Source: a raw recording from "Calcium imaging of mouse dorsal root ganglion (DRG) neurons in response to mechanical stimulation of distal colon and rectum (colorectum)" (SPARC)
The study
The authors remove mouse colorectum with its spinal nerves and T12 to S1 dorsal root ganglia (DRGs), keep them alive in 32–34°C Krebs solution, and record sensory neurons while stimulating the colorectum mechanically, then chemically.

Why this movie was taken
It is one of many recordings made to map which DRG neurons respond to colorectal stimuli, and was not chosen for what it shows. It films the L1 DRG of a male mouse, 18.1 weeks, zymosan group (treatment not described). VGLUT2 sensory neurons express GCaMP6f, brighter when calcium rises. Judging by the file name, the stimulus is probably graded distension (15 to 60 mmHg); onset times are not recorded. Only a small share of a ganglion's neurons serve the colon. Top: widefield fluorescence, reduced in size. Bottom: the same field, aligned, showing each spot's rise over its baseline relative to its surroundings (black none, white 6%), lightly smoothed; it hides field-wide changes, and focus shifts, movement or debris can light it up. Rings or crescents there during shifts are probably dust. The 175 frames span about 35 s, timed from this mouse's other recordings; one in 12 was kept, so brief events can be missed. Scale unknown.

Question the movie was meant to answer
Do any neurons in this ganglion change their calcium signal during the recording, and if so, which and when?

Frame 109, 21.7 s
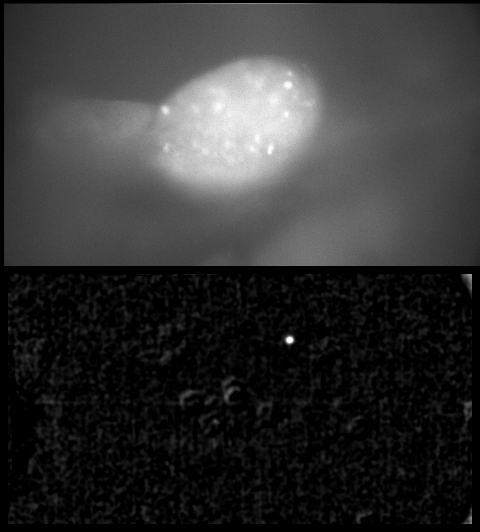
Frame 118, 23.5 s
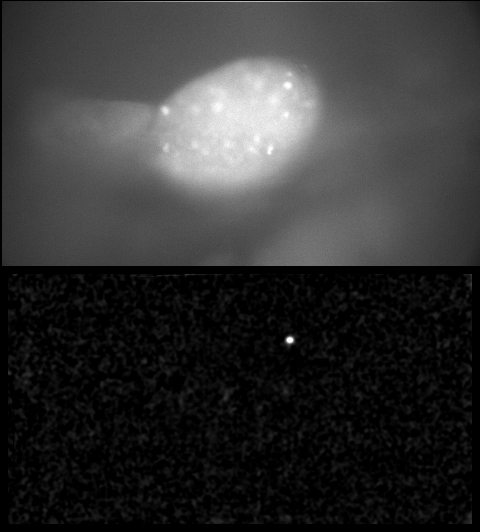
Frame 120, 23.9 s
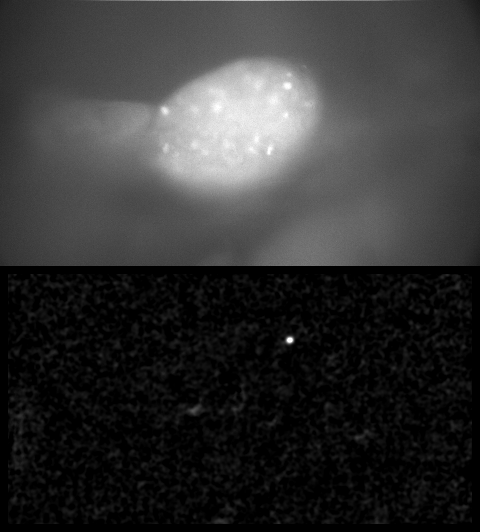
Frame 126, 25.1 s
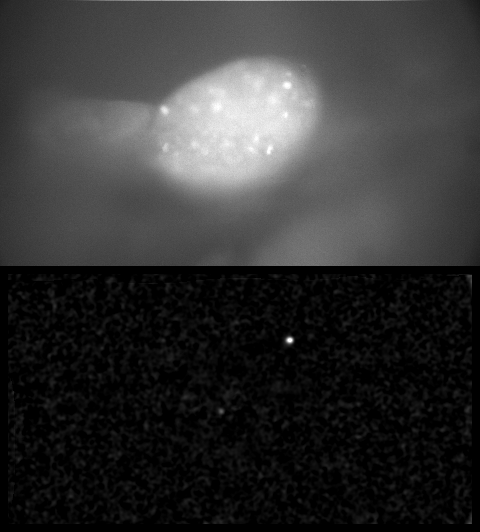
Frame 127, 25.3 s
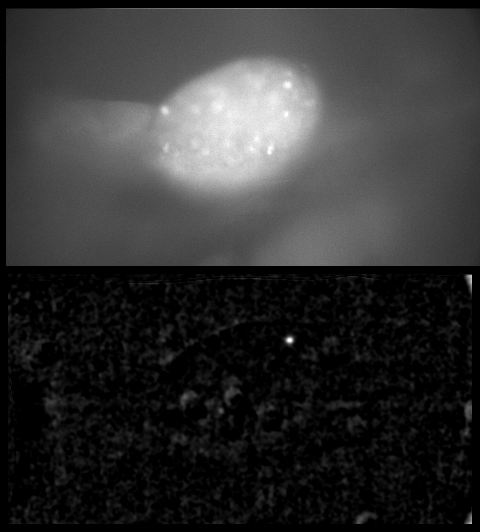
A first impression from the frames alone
One neuron gives the largest response about 1 s into the third displacement, ignores the larger fourth, then fires again with the ganglion still. Seen: the spot is absent at 19.1 s, faint at 19.9 s and at the display ceiling by 20.9 s. Its fall begins near the return at 23.5 s and continues through the largest displacement. A compact rise returns at the same tissue position by 34.0 s, with no movement. Established: a plain stretch afferent should fire at least as hard at a higher pressure. Inference: intrinsic bursting, an afferent that adapts or is inactivated after one strong response, or a late drive such as colonic contraction. The start and end match with step 3 is suggestive, but it happens once.

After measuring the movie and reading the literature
Neuron's apparent stretch response may be ongoing bursts
One nerve cell in a ganglion attached to the gut lit up about a second into the third probable stretch, showed no large new rise at the fourth and lit again at rest, but in another recording it was also active before any visible stimulus, so it may simply be firing in bursts of its own.

First, the limits. The link to the third displacement rests on one event in one cell in one movie. No other opened distension movie images this plane, no unstimulated recording was available, and a pooled timing test was inconclusive: 5 of 13 rises in 7 cells fell within 2 s of a step start against 3.0 expected, p=0.11-0.14, and as low as 0.05 at one stricter threshold.

What is seen is solid. A neuron near the far margin of the L1 ganglion is quiet through the first two probable distension steps (-0.1%, SD 0.3%), rises from 19.7 s, about 1 s after the third displacement begins, peaks at 10% near 22 s and declines through the fourth. A second rise begins about 33.4 s with the tissue still and reaches 4.5%. Both share one compact position, and the partly clipped bright neighbour does not rise, so leakage, movement and dust do not explain them. "Ignores the fourth" means only that no large new response occurred: about 3% could hide on the falling trace, and focus shifts then. Another cell reaches a similar amplitude.

Processing is an unlikely source. Timing came from the fluorescence panel, not the smoothed, saturating lower one. One frame in 12 was kept, so single spikes are lost, but these events last seconds. Widefield overlap could merge two cells, yet the centroids agree within 0.3 px.

The most telling evidence is the shear recording with the same layer label. There the spot is about 5% up at frame 1 and steps to 8.8% by 2.6 s, before flow jitter appears at 5.2-5.4 s; it returns to baseline during flow. Of its 4 steep rises in two recordings, 2 had no visible stimulus, 1 followed displacement and 1, at 4.8 s, is too close to flow onset to assign. Flow onset is inferred from jitter, and what preceded the movie is unknown.

I hold ongoing bursting with chance alignment at about 60%, an adapting or inactivated stretch afferent at 22% and contraction drive at 13%. Spiking, site of origin and any zymosan effect are untested.

The text read in PMC7991386 classifies afferents by pressure threshold and shear and discusses neither ongoing bursts nor a cell answering one step but not a larger one. The nearest paper opened, PMC11017743, already shows spontaneous DRG calcium transients in inflamed mice. What remains is a caution about this cell: one response aligned with a pressure step does not establish its threshold class.

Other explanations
1. High-threshold stretch afferent that adapted or was inactivated after step 3, plus separate ongoing bursts; about 22%. For: onset about 1 s into step 3; faster fall after the return; possible hidden step-4 response; weak excess of rises within 2 s of steps across cells. Against: 2 of 4 rises of this cell had no visible stimulus; no second stretch-linked event.
2. Peripheral drive such as colonic contraction or residual tone; about 13%. For: seconds-long events, an attached gut, several cells active one after another. Against: no displacement accompanies event 2; cells are not synchronous. Contraction was not measured, and this overlaps with ongoing bursting if bursts start in the gut endings.
3. Movement, focus, dust or neighbour leakage; about 2%. Against: fixed centroid, compact shape, neighbour not rising, second rise with zero displacement, same place in an independent movie; dust rings lie elsewhere.
4. Calcium event without spikes, or satellite glia; about 3%, not testable here; the round compact shape favours a soma.

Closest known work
Nearest: PMC11017743 (opened): in vivo GCaMP6s imaging of L4 DRG shows spontaneous calcium transients after CFA inflammation (32% of neurons by the lidocaine method; algorithm 31.5% versus 10.2% in controls); lidocaine on the nerve blocked 92%. Same: DRG transients without a stimulus in an inflammation model. Differs: hind paw, in vivo, minutes long, with nerve block. Left as new: only that one such cell, in an ex vivo colon preparation, coincided with a distension step.
PMC7991386 (opened): same lab and method; evoked classes, not ongoing bursts.
PMC6513768 (opened): earlier lumbosacral version; GCaMP6f usually returns to baseline in 1-2 s, so a roughly 10-s event suggests a spike train (inference).
PMC3081829 (abstract only): spontaneous activity and oscillations in injured DRG neurons; a lead only.

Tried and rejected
Neighbour leakage, misalignment and dust: rejected. Absence of a step-4 response: not provable at about 3% or less. Lyr1/Lyr3 distension: site flat, but wrong plane. Lyr1-shear spot as the same cell: rejected, about 5 px away while the neighbour landmark agrees within 0.5 px. Automatic event search: many hits at step 4 in Lyr1/Lyr3 follow displacement and were not counted. Pooled timing test: run, inconclusive. My earlier statement that no traced cell rises during step 4 holds at the 1.2%/s threshold; at a lower threshold cell F has a small rise at 24.9 s, at the step-4 start, which may be focus. Lyr3 shear 'movement from frame 1' in a check was a threshold error; jitter there starts at about frame 27. Whether planes were recorded simultaneously: unresolved. Searches on zymosan-sensitised afferents and adaptation found no closer case.

